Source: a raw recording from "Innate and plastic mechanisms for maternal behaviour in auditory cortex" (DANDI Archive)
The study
Mouse pups away from the nest emit ultrasonic distress calls, and virgin females housed with a mother and litter can come to retrieve them. The authors imaged calcium in excitatory or inhibitory neurons of female auditory cortex while playing tones, pup calls and tempo-morphed calls. 'Prototypical' calls have the most common interval between syllables.

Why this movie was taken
It is one of many recordings, made to compare responses before and during co-housing; it was not chosen for what it shows. Mouse NV21 (C57BL/6 virgin female, co-housed) was imaged in vivo 24 h after first retrieving pups. The file name lists calls 71b and 61f (prototypical) and j21 (non-prototypical); sound times are not stored, so no change can be tied to a call. Single grey panel: two-photon imaging of a calcium indicator (type not recorded) in excitatory neurons; a cell brightens as calcium rises with firing. Clip 0 to 59.14 s, 232 frames, about 0.26 s apart, from raw frames 297-530 of 1220. Running mean of 3 frames (0.8 s) blurs fast events; light smoothing, fixed contrast, gamma 0.7, enlarged 1.5-fold. Motion and bleaching are uncorrected, so shifts or focus changes can mimic signals. Scale and orientation unknown.

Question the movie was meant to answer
Which excitatory neurons, if any, change calcium while pup calls are played at this stage of co-housing, and how?

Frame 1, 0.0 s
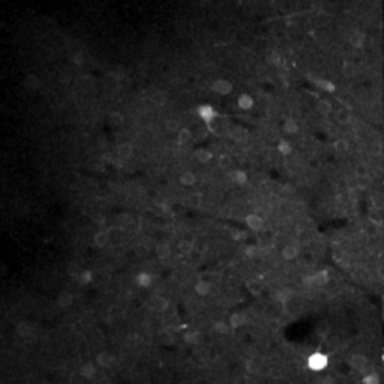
These are excitatory neurons in the auditory cortex of a living virgin female mouse, filmed a day after she first retrieved pups. When such a cell fires, calcium enters through voltage-gated channels and binds the indicator, which brightens within a fraction of a second and fades over about a second or more as calcium is pumped out. In other work, sound-driven spiking here is often sparse, because thalamic and recurrent excitation is held in check by local inhibition. The experiment asks which cells pup calls recruit, and whether the rhythm of the syllables matters.

Most labelled somata sit at low calcium: they are faint rings, with indicator in a thin shell of cytoplasm around an indicator-poor nucleus. A few are filled and brighter, including one with visible dendrites and a saturated one beside a large unlabelled profile, probably a blood vessel. Filled nuclei often reflect heavy indicator expression or poor cell health, so these cells need not be firing, and further rises in the saturated soma could be hidden. Diffuse neuropil signal comes from unresolved dendrites and axons, and thinner dark tracks are probably capillaries. One frame cannot separate activity from expression, so this serves as the baseline.

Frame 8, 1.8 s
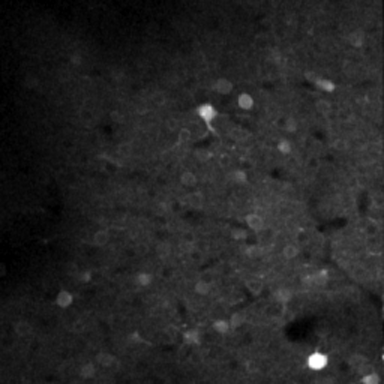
A small group of neurons in the lower part of the field has probably begun firing together. The clearest is a soma near the dim edge: barely outlined at first, it brightens steadily from about 0.5 s and is still rising at 1.8 s, as repeated spikes would do if calcium entered faster than pumps removed it. Two somata below the centre, a third to their left with a short process, and the neuron above the large probable vessel rise over the same second. The neuropil around them brightens by several per cent, consistent with shared activity in local axons and dendrites.

A soma just above the dim-edge cell does the opposite: it peaks at about 0.5 s and is already fading, so its burst probably began as the clip opened. The vessels, capillaries and most quiet ring-shaped somata keep their place and outline throughout. A large axial shift is therefore unlikely to explain these rises, though a small one cannot be excluded without a calcium-independent label.

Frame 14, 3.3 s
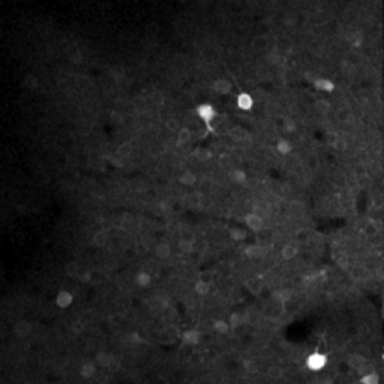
The round neuron beside the bright, dendrite-bearing cell has probably begun a burst. Its soma climbs from about 2 s and is still brightening at 3.3 s, as a bright rim around a dimmer centre with a thin process beside it. Calcium enters through the plasma membrane and reaches the nucleus by diffusion, so the cytoplasm would lead; a section nearer mid-cell could also give a rim, but the soma just above-left hardly changes. Its filled look at 1.8 s need not indicate a leaky nucleus.

The large dendrite-bearing neuron fires too: its soma peaks near 2.6 s, and its lower dendrites brighten near 2.3 s and fade sooner. The dim-edge neuron peaks at about 2.6 s and begins to recover. The somata below the centre, their left-hand neighbour and the neuron above the vessel peak between 2.0 and 2.3 s with the surrounding neuropil, then decline together, which suggests a brief shared volley in a local group. Most other neurons show no clear rise.

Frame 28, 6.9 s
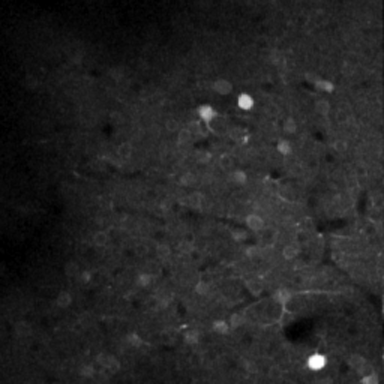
The neuron near the dim edge is recovering as pumps clear its calcium. It fades from its earlier peak, brightens slightly near 5 s, and is a faint ring by 6.9 s; its neighbours keep their outlines, so a real transient is the best reading.

A soma in the lower centre sharpens with radiating dendrites around 4.4 to 4.6 s and then dims, as a brief burst would. From about 5.9 s the neuron above the large probable vessel brightens along several long dendrites, as backpropagating spikes opening dendritic calcium channels would produce. Neighbouring lower-field somata, scattered puncta and the neuropil rise with it, while the capillaries beside it stay in place. The local group is therefore probably firing together again rather than coming into focus.

The round bright neuron rises in two steps, near 3.8 and 5.5 s, changing from a rim to a filled disc, as expected if calcium also enters the nucleus. It starts to decline after about 6 s. Most other somata stay near baseline.

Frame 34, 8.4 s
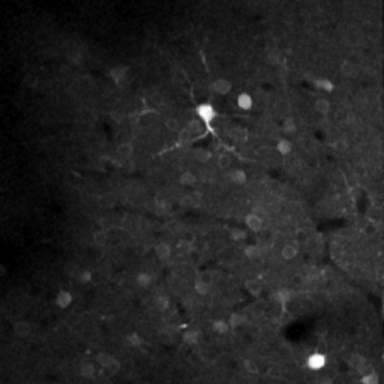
Two waves of firing probably follow each other here. The local group in the lower field peaks first, between about 7.2 and 7.9 s: the neuron above the large vessel, several somata below the centre and the neuropil around them brighten together, and a soma just below-left of the large dendrite-bearing neuron comes up with them. The vessel-side dendrites then fade by 8.4 s, as quick clearance from thin branches would produce.

The large dendrite-bearing neuron fires next. From 7.4 s its soma brightens to near saturation, and branches on both sides and above it brighten to 8.4 s, as backpropagating spikes would load them. A soma and a process near the dim upper region brighten from about 7.7 s. The capillaries do not move during either wave, so refocusing is a poor explanation.

The neuron near the dim edge has fired again, rising from about 7.2 s to a peak near 7.9 s. The round bright neuron keeps dimming as its calcium is cleared. Most other somata show no comparable rise.

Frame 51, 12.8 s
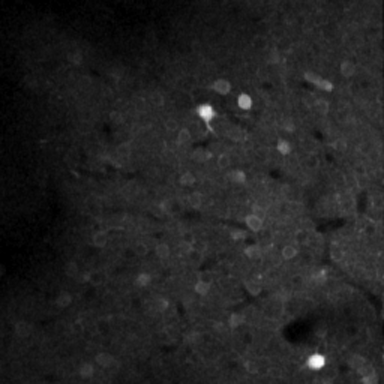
The neuron just above the round bright cell has probably fired a brief burst, the clearest new event here. A dim disc until 10.0 s, it is a bright cytoplasmic rim with a process by 10.8 s, then loses half its rise within about a second; its centre catches up with the rim as it fades, as if calcium reached the nucleus later. Its neighbours barely change, so calcium entry and clearance fit well.

The large dendrite-bearing neuron loses its branches from about 8.7 s while its soma stays near saturation until about 10.5 s. Thin dendrites, with more membrane per volume, probably clear calcium faster than the soma, although saturation hides the start of the somatic decline. The neuron near the dim edge stays bright to about 10 s, then recovers to a faint ring.

A lower-centre soma with radiating dendrites peaks near 10.2 s with its neighbours and the neuropil, another small shared event. Separate neurites beside the right-hand vessels flare at 10.5 and 11.0 s, and one cell of a touching pair in the upper right rises weakly near 12 s.

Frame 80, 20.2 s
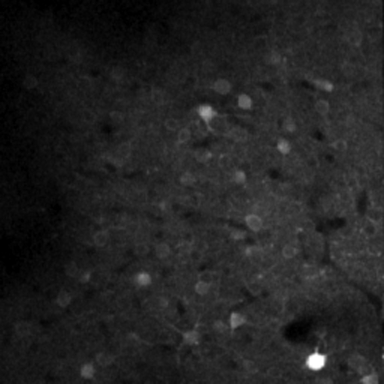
Several excitatory neurons in the lower part of the field have probably fired one after another. The saturated neuron beside the large vessel leads: its dendrites light up from 14.1 s, rise again to a peak near 16.6 s, then largely fade by 20 s, as expected if backpropagating spikes opened dendritic calcium channels. Its soma is clipped at the centre, but its edge brightens at the same onset, supporting firing.

The neuron near the dim edge rises from 15.6 s and peaks near 16.6 s. A soma below it follows, peaking near 17.2 s with two curving dendrites. The round cell to their right climbs from 16.9 to 17.7 s, and a long thin process to its lower right lights up faintly with it. A pyramidal-shaped neuron left of the vessel then flares with a dendrite, peaking at 18.7 s. Each has begun to recover by 20.2 s, when the lower-centre soma with radiating dendrites brightens again. Neighbouring rings and capillaries barely change, so a focus shift is a poor explanation.

The spread of onsets over several seconds suggests separate bursts, spontaneous or call-driven, rather than one shared volley.

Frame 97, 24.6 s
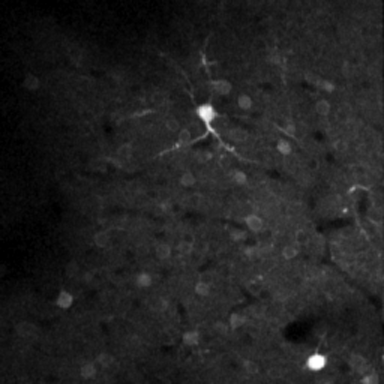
The large dendrite-bearing neuron has probably fired a strong burst, loading soma and dendrites with calcium together. Declining slowly until about 23.1 s, it is brighter with a forked lower dendrite by 23.8 s, and by 24.6 s its soma nears saturation and branches extend above and below. Backpropagating spikes opening dendritic calcium channels would do this. Most surrounding somata and the capillaries stay as they were, so refocusing is unlikely to be the main cause. Unconnected processes also light up to its left and near the right-hand vessels from about 23.6 s; these are probably active dendrites or axons of other cells.

The neuron near the dim edge brightens from 23.0 s, another burst close in time to this one. These two cells also rose close together around 7.5 s, hinting at a shared drive.

Earlier, the local group fires together: the lower-centre soma peaks near 21.2 s with its two neighbours, the soma just below-left of the large neuron and the neuropil. It fades with its dendrites by about 23 s, completing that transient before the later pair rises.

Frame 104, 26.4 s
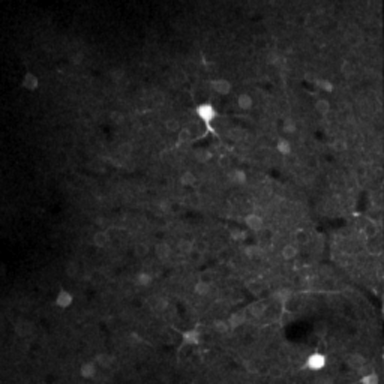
A neuron just left of the large vessel has probably fired a brief burst. It is hardly visible at 24.6 s, peaks near 25.5 s, and is a dim ring by 26.4 s while its immediate neighbour changes little, fitting calcium entry and clearance.

The large dendrite-bearing neuron is probably recovering: its branches fade steadily from about 25 s while its soma stays near saturation, as when thin dendrites clear calcium first.

From about 25.7 s the local group in the lower field fires again. The neuron above the vessel brightens along its long dendrites, the lower-centre soma regains its radiating ones, and their neighbours and the neuropil rise with them by 26.4 s, as backpropagating spikes across several connected or commonly driven cells could do. The nearby capillaries hold their shape, so axial movement adds little.

A faint ring-shaped soma also appears near the dim upper margin, rising from 24.3 to about 25.5 s and then fading only slightly, as a slower burst would. The neuron near the dim edge peaks near 25.3 s and remains bright.

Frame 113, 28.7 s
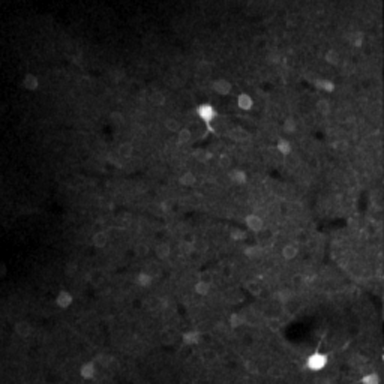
The round neuron beside the large dendrite-bearing cell has probably started a burst. It brightens slowly from about 27.6 s, then jumps between 28.2 and 28.7 s to a bright rim around a dimmer centre, while the soma just above and to its left hardly changes. That local, fast step suits calcium entering the cytoplasm ahead of the nucleus. The saturated neuron's dendrites brighten from about 27.9 s as the edge of its soma rises, so this cell is probably firing too, close in time to the round neuron. The two might share a drive; a small depth change remains possible but the vessels do not show one.

The vessel-side and lower-centre neurons lose their dendrites between about 26.6 and 28.2 s, along with puncta beside the right-hand vessels, one of which peaks at 26.9 s. Their loss follows a shared rise, so clearance after a common volley explains it. The large neuron's branches keep shortening, consistent with continued recovery, and the dim-edge neuron rises slightly again near 27.8 s before fading. Most other somata stay near baseline.

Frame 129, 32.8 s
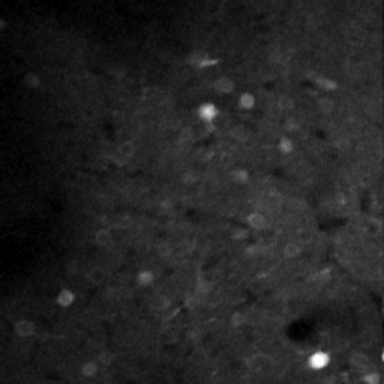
The neuron near the dim edge has probably fired again, after its earlier calcium had been cleared. It fades from 28.7 s to a barely visible ring by about 31.2 s, which fits recovery, then rebrightens between 31.5 and 32.8 s. A soma above the large neuron lights up with a short bright process over the same second, and a faint soma with dendrites in the lower centre begins to rise from 31.5 s, so several cells become active close together.

The tissue also slides sideways from about 31.2 s, by up to half a per cent of the field, and the resulting blur makes faint ring-shaped somata hard to see at 32.8 s. Sideways motion would not fill one soma, but weak changes here are less certain.

The round neuron turns from a rim into an evenly filled, slowly dimming disc, and the saturated neuron loses its dendrites by about 31 s, both consistent with recovery. The large neuron's soma dims gradually as its calcium is cleared. A neurite beside the right-hand vessels flares near 31.2 s, perhaps local dendritic or axonal activity. No broad recruitment is evident.

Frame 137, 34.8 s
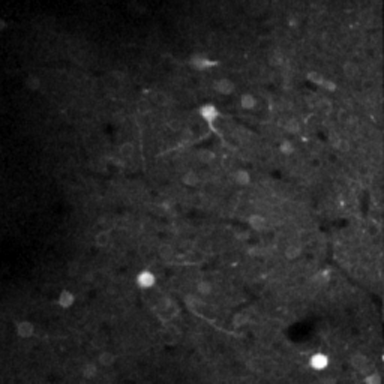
The round neuron to the right of the dim-edge cell has probably fired a second burst, after the one near 17.7 s. It climbs steeply after 34.1 s and is near saturation at 34.8 s. A long process left of the large vessel lights up with it from 34.6 s, as it did faintly during the earlier burst, so it may be one of this cell's dendrites or a regular partner's. The dim-edge neuron changes little, so local calcium entry fits best.

A faint soma at the dim left margin fires as well: its thin beaded process brightens by 33.5 s and the soma peaks near 34.3 s. A lower-centre soma with a short oblique dendrite peaks close to the same time.

The large dendrite-bearing neuron regains its forked lower dendrite from about 33.8 s while its soma brightens modestly to 34.6 s, which fits a small burst reaching the branches. Puncta and the neuropil in the upper half begin to rise by 34.6 s. The tissue is still displaced sideways, so the faintest of these changes are uncertain. Few other somata rise strongly.

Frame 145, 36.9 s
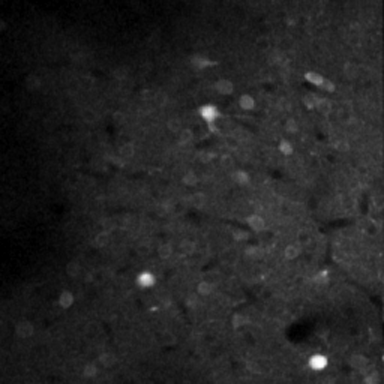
A brief, widespread activation probably sweeps the upper and right-hand neuropil, with neurons there firing in its wake. At about 35 s the neuropil is brightest, by roughly 15% in the upper right, with many short neurites and puncta lit; it decays over about two seconds, as calcium in fine axons and dendrites would. The long process left of the large vessel and the large neuron's side branch fade at the same pace, so clearance explains their loss.

The left cell of a touching pair beside a capillary in the upper right rises from 34.8 to 36.4 s, together with a soma just below the pair. Their shared rise and slow peak suggest firing, although the right partner dims slightly, which a small shift could also cause. The large neuron's soma brightens again near 35.8 s without its branches.

The tissue is still displaced sideways by about half a per cent of the field, so a small change of depth cannot be excluded here. The round neuron near the dim edge declines slowly from its 35 s peak, consistent with recovery, and the dim-edge neuron fades gradually. Most other somata stay near baseline.

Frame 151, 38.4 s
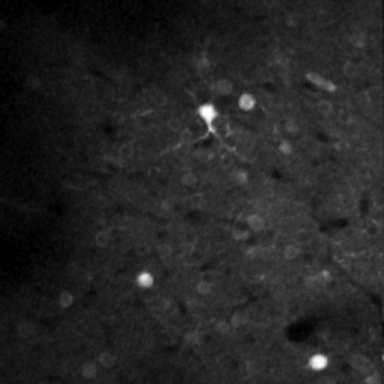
The round neuron beside the large dendrite-bearing cell has probably fired a burst. It turns from a dim disc into a brighter soma with a weakly defined rim, mainly between 37.4 and 37.9 s, and it stays bright to 38.4 s. The soma just above-left hardly changes. The saturated neuron's dendrites stay dark, so this rise does not depend on a depth at which they appear.

The large neuron is firing too: its soma brightens from about 37.1 s, its lower dendrite forks by 37.6 s, and long branches are visible by 38.1 s, as backpropagating spikes would load them. The round neuron near the dim-edge cell, which had been recovering, turns upward again from about 37.9 s, a probable second burst on top of its remaining calcium. These three onsets fall within about a second of one another, suggesting a shared drive.

In the upper-right pair, the left cell and the soma just below the pair dim while the right cell brightens. Calcium clearance in one group and firing in another would do this, though a small shift in depth cannot be excluded.

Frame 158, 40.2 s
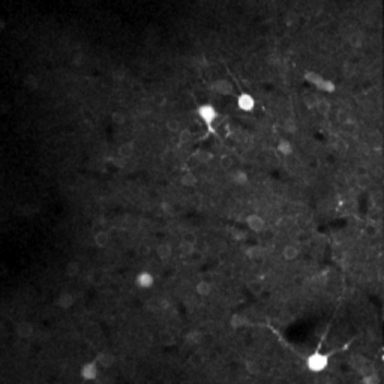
Several neurons probably burst within about two seconds. The soma below the dim-edge neuron brightens abruptly from 38.4 s with dendrites, peaks at 39.4 s, and has lost about a third of its rise by 40.2 s, as a short burst and clearance would produce. The saturated neuron gains three dendrites around the large vessel from 38.7 s, brightest near 39.9 s, while the edge of its soma brightens too, so backpropagating spikes are the likelier cause. This cell and the soma also fired close together near 17 s, hinting at a common input.

The round neuron beside the large cell pauses, then climbs again from about 39.2 s, first at its rim and then to near saturation, with a thin upward process by 39.9 s. Its little-changed upper neighbour supports firing.

The large neuron's long branches fade from 38.7 s while its soma stays near saturation, as thin dendrites clearing calcium first would show. The lower-centre soma has a smaller transient peaking near 39.2 s. A neurite by the right-hand vessels flares from 39.4 s, probably local activity.

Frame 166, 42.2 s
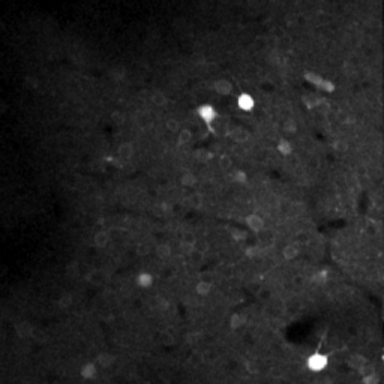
The round neuron beside the large dendrite-bearing cell has probably kept firing. Its dimmer centre fills by 41.0 s and the whole soma stays saturated to 42.2 s, as expected if calcium also rises in the nucleus after the cytoplasm. The saturated neuron's dendrites fade over the same seconds, so the two signals are independent and a shared focal depth does not explain the round cell's rise.

Elsewhere most cells are recovering. The large neuron's lower branches, the saturated neuron's dendrites and the neurite by the right-hand vessels fade, the neuropil dims by several per cent, and the round neuron near the dim edge declines. Against the dimmer neuropil, quiet ring-shaped somata stand out more clearly without having moved.

A short process far to the left of the large neuron flares from 40.5 s, peaks near 41.0 to 41.2 s and fades to about 42.2 s, probably local neurite calcium. The soma just below the upper-right pair rises again to a peak near 41.2 s with the pair's left cell. The soma below the dim-edge neuron fades further. Somatic recruitment remains sparse.

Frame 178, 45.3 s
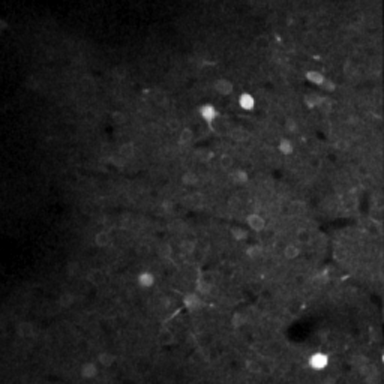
A neuron in the lower centre, above the one with radiating dendrites seen earlier, has probably begun to fire. Its soma brightens from about 43.8 s and is still rising at 45.3 s, with several radiating dendrites sharpening as it does, as backpropagating spikes would load them. It is a separate cell: the earlier one stays dim, so this burst says nothing about the reality of that cell's events. Short processes in the upper field and near the right-hand vessels light up from about 44.3 s, which may be neurites active at the same time.

The round neuron beside the large dendrite-bearing cell stays saturated until about 43.6 s, then dims gradually, as expected if spiking slows and pumps clear its calcium. The large neuron's soma dims with it.

The soma just below the upper-right pair peaks near 44.5 s, and the pair's left cell follows as a bright rim while its partner fades, so different cells are active in turn. The round neuron nearer the dim edge rises modestly between 44.0 and 44.8 s, perhaps a few more spikes. No broad recruitment appears.

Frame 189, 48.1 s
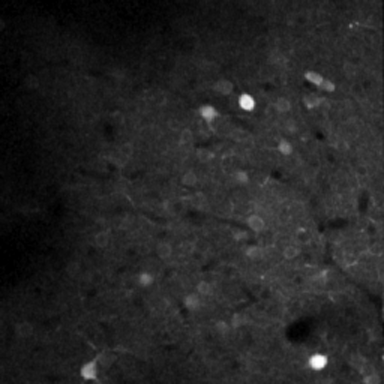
A neuron at the lower edge of the field, near the dim side of the tissue, has probably fired a burst, its third here after those near 17.2 and 39.4 s. Its soma is a dim disc until about 47.1 s, brightens from 47.4 s and is bright by 48.1 s, with dendrites reaching upward and sideways, as backpropagating spikes would produce. The faint soma touching it hardly changes, which favours calcium entry. The same dendrites appeared with its earlier bursts.

Neurites left of centre and beside the right-hand vessels begin to light up by 48.1 s, and the neuropil starts to brighten, suggesting that wider activity is beginning.

The lower-centre neuron that fired from 43.8 s reaches its peak near 46.3 s, then loses its dendrites by about 47.6 s while its soma dims more slowly, as clearance would produce. The left cell of the upper-right pair and the soma below it peak near 46.6 to 46.9 s. The large neuron dims gradually, consistent with recovery.

The round neuron beside the large cell turns from decline to a modest rise after 47.1 s, perhaps renewed spiking.

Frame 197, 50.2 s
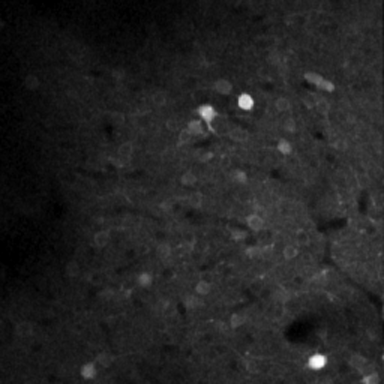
The neuropil across the middle and lower field has probably carried one brief, shared burst of activity, the broadest event so far in this region. It brightens by about a tenth to a peak at 48.6 s, with many dendrites and axons lit at once, and has mostly decayed by 50 s. In other cortex, such neuropil signals sum the axons and dendrites of many neurons (PMC5519560). The neuron above the large vessel brightens with its long dendrites, and a soma below the centre rises with it, repeating the grouping seen around 2, 7.5, 21 and 26.5 s.

A neuron just below-left of the large dendrite-bearing cell fires in the same event: it rises from about 48.1 s, peaks near 49.2 s and has only just begun to fade by 50.2 s. It also rose with this group near 7.9 and 22 s. The large neuron's soma brightens modestly from 49.2 to 49.9 s.

The lower-edge neuron fades and loses its dendrites, as calcium clearance would produce. Capillaries keep their positions, although fine structure differs most from usual at the peak, so a brief small shift may add to some neurites.

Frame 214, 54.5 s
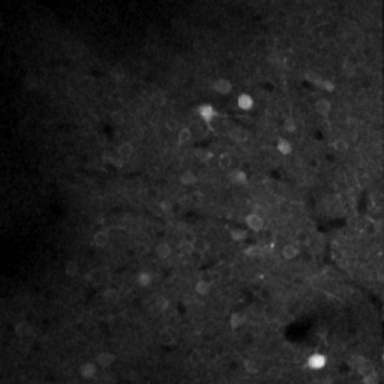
Dendrites or axons in the lower right probably carried a brief burst of calcium, while the nearby somata stayed quiet. Several separate short segments, one just above a ring-shaped soma and others left of the right-hand vessels and above the large one, flare weakly near 50.7 s, then together and much more strongly at 53.0 s. Most have lost half their rise within about a second and have faded by 54.5 s. Nearby rings and capillaries hold steady, so movement explains this poorly. The segments could be branches of one out-of-plane neuron invaded by backpropagating spikes, or several co-active neurites.

The round neuron beside the large cell brightens slightly to about 50.7 s, then fades gradually, consistent with calcium clearance. The neuron below-left of the large cell declines smoothly from its plateau and is close to baseline by about 52 s; this slow recovery, after a rise with its neighbours, fits a calcium transient and not a cell drifting out of focus. The large neuron's soma is dim and slowly changing. No soma shows a strong new burst.

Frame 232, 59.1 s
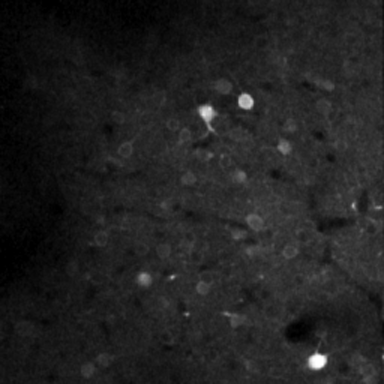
Several excitatory neurons have probably fired in turn, again without broad recruitment. The saturated neuron's dendrites light up from 54.8 s, peak at 56.1 s and largely fade by 57.6 s, as backpropagating spikes would produce, and the edge of its clipped soma brightens over the same second. The round neuron beside the large cell shows no rim then, and most other somata hold steady, so the two cells' signals are separate.

The large neuron brightens from 56.8 to about 58.1 s with long branches, which fade by 59.1 s while its soma stays bright; faster dendritic clearance fits. A neurite beside the right-hand vessels and the soma below the upper-right pair also peak near 57 s. The round neuron to the right of the dim-edge cell then rises between 57.6 and 58.4 s while its neighbours barely change, another clear burst.

By 59.1 s, the round neuron beside the large cell is rising with a bright rim, and short segments flare in the lower field and by the right-hand vessels. Calcium entry is the likelier cause of both, but the clip ends before recovery. Whether calls drove any of this remains unknown.

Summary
Excitatory neurons in auditory cortex admit calcium when they spike, then clear it over about a second or more. In awake rat auditory cortex, sounds typically drive high firing rates in fewer than 5% of neurons at any instant (PMC2214813). Here, most labelled somata stayed near baseline while a few fired repeatedly. The neuron near the dim edge rose from 0.5, 7.2, 15.6, 23.0 and 31.5 s, then fell quiet. The lower-edge neuron burst near 17.2, 39.4 and 48.1 s, and the round neuron nearer the dim edge near 17.7, 35, 38.7 and 58.4 s. The large dendrite-bearing and saturated neurons repeatedly loaded soma and dendrites together. The round neuron beside the large cell had the longest event, rising from 37.4 s, saturated from about 41 to 43.6 s, then recovering slowly. A lower-field group rose together with its neuropil around 2, 7.5, 21, 26.5 and 48.6 s, and a wider neuropil event peaked in the upper right at 35 s. Vessels and quiet somata kept their places, so movement explains little of this, apart from a sideways slide between about 31 and 37 s and possibly a brief shift near 48.6 s.

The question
The movie answers this partly. It shows which neurons probably changed calcium during the session, but not whether pup calls caused it, because sound times are missing. Somatic changes were sparse; many were staggered, but some were shared within a local group. The best somatic evidence is the local rise and decay above the round bright cell (10.0 to 12.8 s), the pyramidal neuron left of the vessel (peak 18.7 s), the steep rise in the round neuron nearer the dim edge (34.1 to 35.1 s), and the round bright neuron's climb from a dim disc at 37.1 s to saturation by 41 s. One clip cannot reveal prototypical-call preference or an effect of co-housing.

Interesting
1. The round neuron beside the large cell brightened at its rim before its centre caught up, near 3, 39.4 and 59 s (the last rise is cut off), and the neuron above it did the same at 10.8 s. Spiking may have carried calcium into the nucleus; in hippocampal neurons calcium crosses the nuclear envelope freely and can trigger genomic events (PMC1950097). I have moderate confidence, since a depth change also fills a soma. A nuclear-targeted indicator with a calcium-independent structural label would test it.

2. Several separate neurites flared together at 53.0 s while nearby somata stayed quiet, and short segments flared again at 59.1 s. They could be one out-of-plane neuron's branches or co-active axons. I am fairly confident of calcium entry at 53.0 s, less so at 59.1 s. Sparse labelling with volumetric tracing would identify their source.

3. The lower-field group, including the neuron above the large vessel and three somata below the centre, also rose together in another recording of the same field. They may share an input, perhaps sound-driven, or brain-state changes, and neuropil light may inflate their agreement. I am fairly confident that they covary, but not why. Aligning these events with sound times and body movement would separate the explanations.

